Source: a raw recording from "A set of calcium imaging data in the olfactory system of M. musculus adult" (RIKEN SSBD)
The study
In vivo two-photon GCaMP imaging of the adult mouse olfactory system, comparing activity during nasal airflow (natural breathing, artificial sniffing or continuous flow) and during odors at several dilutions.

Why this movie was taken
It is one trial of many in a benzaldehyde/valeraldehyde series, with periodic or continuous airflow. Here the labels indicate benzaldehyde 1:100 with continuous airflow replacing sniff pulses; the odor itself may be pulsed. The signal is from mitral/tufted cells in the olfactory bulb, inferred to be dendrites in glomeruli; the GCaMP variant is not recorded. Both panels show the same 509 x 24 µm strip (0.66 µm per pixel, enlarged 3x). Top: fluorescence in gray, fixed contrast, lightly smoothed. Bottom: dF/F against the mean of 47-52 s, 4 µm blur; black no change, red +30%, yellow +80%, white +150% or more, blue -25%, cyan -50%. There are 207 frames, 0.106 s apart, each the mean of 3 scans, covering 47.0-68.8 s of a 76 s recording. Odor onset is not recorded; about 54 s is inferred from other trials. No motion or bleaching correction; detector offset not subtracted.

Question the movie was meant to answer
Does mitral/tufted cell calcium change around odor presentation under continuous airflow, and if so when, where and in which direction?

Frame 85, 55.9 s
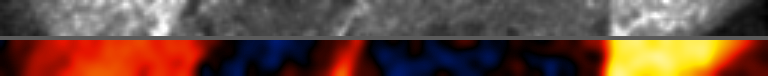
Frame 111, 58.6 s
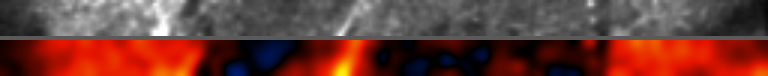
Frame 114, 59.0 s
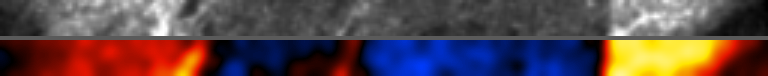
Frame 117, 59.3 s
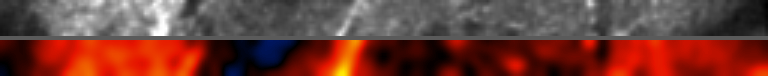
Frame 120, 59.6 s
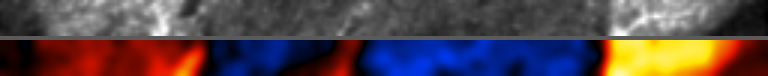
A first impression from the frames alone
Two groups of mitral/tufted dendrites alternate nearly in antiphase at 0.6 s although airflow is labelled continuous. Frames: the late group peaks ten times about 0.61 s apart (55.3-60.8 s) while mid-strip and the oblique process peak near its troughs. No such rhythm occurs before 54.8 s or after about 61 s. According to the earlier comparison, corresponding regions were almost in phase in the companion valeraldehyde trials with periodic airflow. Inference: pulsed odor reaches glomeruli with very different latencies, or inhibition delays one group. With sniff pulses removed, odor-specific latency could set the phase by itself. Opposite focus changes in two tilted dendritic layers remain possible, though sideways movement is small.

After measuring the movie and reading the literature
Neighbouring smell-processing zones fire in alternation to odor
In one recording of a mouse given benzaldehyde, apparently under steady nasal airflow, one patch of its olfactory bulb lit up about a quarter of a second after its neighbours on each 0.6-second cycle, so the patches seemed to take turns; this looks like a large case of the known response delays between odor-processing units.

What cannot be tested comes first. There is one trial of this condition, with no valve or breathing trace, no blank air, no calcium-insensitive channel, and companions that differ in both odor and airflow. The cause of the alternation, and any role of continuous airflow, are therefore untested.

The alternation itself is real in this trial. During the odor epoch, mid-strip dendrites, the oblique process and the brightest neuropil brighten together every 0.606 s, and a block beside the dim right margin brightens in their troughs. Mid-strip is in the lower half of its range at 10 of 10 late peaks, clearly so at 9; the first cycle overlaps. All 96 late tiles, but none of 192 mid-strip tiles, lie more than 120 degrees away from mid-strip. The lag is 163 degrees with no drift across windows. The late block starts later, by 1.4 frames, and ends later, by about 0.28 s, so it is delayed rather than leading. More than two timings exist: a second late spot drifts, and the far-right edge leads by about 40 degrees.

Averaging three scans cannot create it, since all regions are averaged alike and further averaging leaves the lag unchanged. Detector offset and saturation do not alter it. Movement at 0.6 s is at most 0.10 display pixel. Against this, the mid-strip image under odor departs more from baseline than in the companions (0.795 against about 0.955) and left-part shift spread doubles, so a slow focus change is unlikely but not excluded.

In the companions the late block lags by only 17-20 degrees and mid-strip is low at 0 of 20 late peaks.

The simplest account is that pulsed benzaldehyde excites neighbouring glomeruli after different delays. That odor is pulsed and that blocks are glomeruli are inferences. Inhibition or adaptation probably contributes: mid-strip is below baseline at 9 of 10 late peaks, and the lag is longer after the first cycle. Neither shows which region inhibits which.

The nearest paper opened reports odor- and glomerulus-specific input latencies of 197-321 ms between quartiles, with mitral/tufted cells varying more. Glomerular interneurons start over about 150 ms, and benzaldehyde can reorder glomeruli, although there late units were mostly inhibited, unlike here. What is left is a single example of a large, steady lag. The probable source, Iwata and colleagues 2017, was not opened; its citation and the Fig8-S8 file name suggest that the series is plotted there.

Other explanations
1. Inhibition between the regions sets the alternation. For: mid-strip below baseline at 9 of 10 late peaks, lag longer after the first cycle. Against: late reaches only -0.09 before its first rise, a level found in 14% of pre-odor frames. As main cause 15%; as a contributor about 50%. Untested.
2. Removing the sniff rhythm changes the phase. For: both companions, with a sniff rhythm, are near in phase. Against: confounded with odor. As main cause 8%. Untested.
3. Movement or focus change. For: the mid-strip image under odor resembles baseline less here (r=0.795) than in companions (0.957, 0.954), and shift spread in the left part doubles in odor (0.23 vs 0.12 px), with a 0.6 s shift of 0.10 px in left and mid parts. A slow focus change, or selective brightening of some dendrites, could do this. Against: within the cycle, peak and trough images correlate 0.945 (mid) and 0.932 (late), mid similar to companions (0.954, 0.932) though late is below them (0.983, 0.981); late moves 0.03 px; the phase steps within x 590-604; nothing occurs before odor. 3%. A red marker would settle it.
4. Acquisition or display artefact: 5.7 frames per cycle, no duplicate frames; further averaging leaves the lag at 164 deg; late saturation 0.16%. 1%.
5. Late leads rather than lags: late starts and ends later with equal counts. 3%.

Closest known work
Nearest opened: PMC6597857 (passages read), Short & Wachowiak 2019, two-photon imaging under artificial inhalation: sensory-input latencies are glomerulus- and odor-specific, 197-321 ms (25th-75th percentile), and mitral/tufted cells have later onsets and a wider range of peak times. Same: odor- and glomerulus-specific delay. Differs: sniff-driven, including single inhalations; no continuous flow with pulsed odor and no antiphase in passages read. Left as new: one example of a steady 163 deg lag at a 0.6 s cycle under labelled continuous flow.
PMC6397951 (passages read), Homma 2019: juxtaglomerular onset latencies spread over about 150 ms, narrower within a glomerulus. Differs: interneurons, inhalation-timed onsets.
PMC12236928 (passages read): benzaldehyde and methyl valerate swap latency rank of two glomeruli; output cells of later glomeruli are mostly inhibited. Differs: sniff-timed; the late block here is strongly excited, which does not fit that rule.
PMC3027679 (passages read): continuous deodorized flow gave no slow rhythm in rat. Differs: field potentials.
PMC8127944 (word search): mitral/tufted glomeruli and odor plumes; no antiphase passage found.
Iwata et al. 2017 (not opened): probable source.

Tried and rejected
Movement: registration of three strip parts finds 0.6 s shifts of at most 0.10 px, but left-part shift spread doubles and the mid-strip image departs from baseline (r=0.795), so a slow focus change is not fully excluded. Duplicate frames, saturation, extra averaging and offset: no effect on phase. Rhythm outside odor: absent here, while the same measure finds the sniff rhythm before odor in both companions (mid 0.31, 0.30). Growing lag: seen in peak times (0.18 to 0.29 s) but not in windowed phase (p=0.49), whose first window is centred at 56.4 s and so omits the first cycle. Early late-block dip as inhibition: not distinguishable from baseline. Apparent drift of the brightest neuropil in companions: amplitude near noise, ignored; in the companions it is also below half range at 2 and 1 of 10 late peaks. Tile phases over 120 deg in companion 3: 5 of 768, 2 in the bright region.

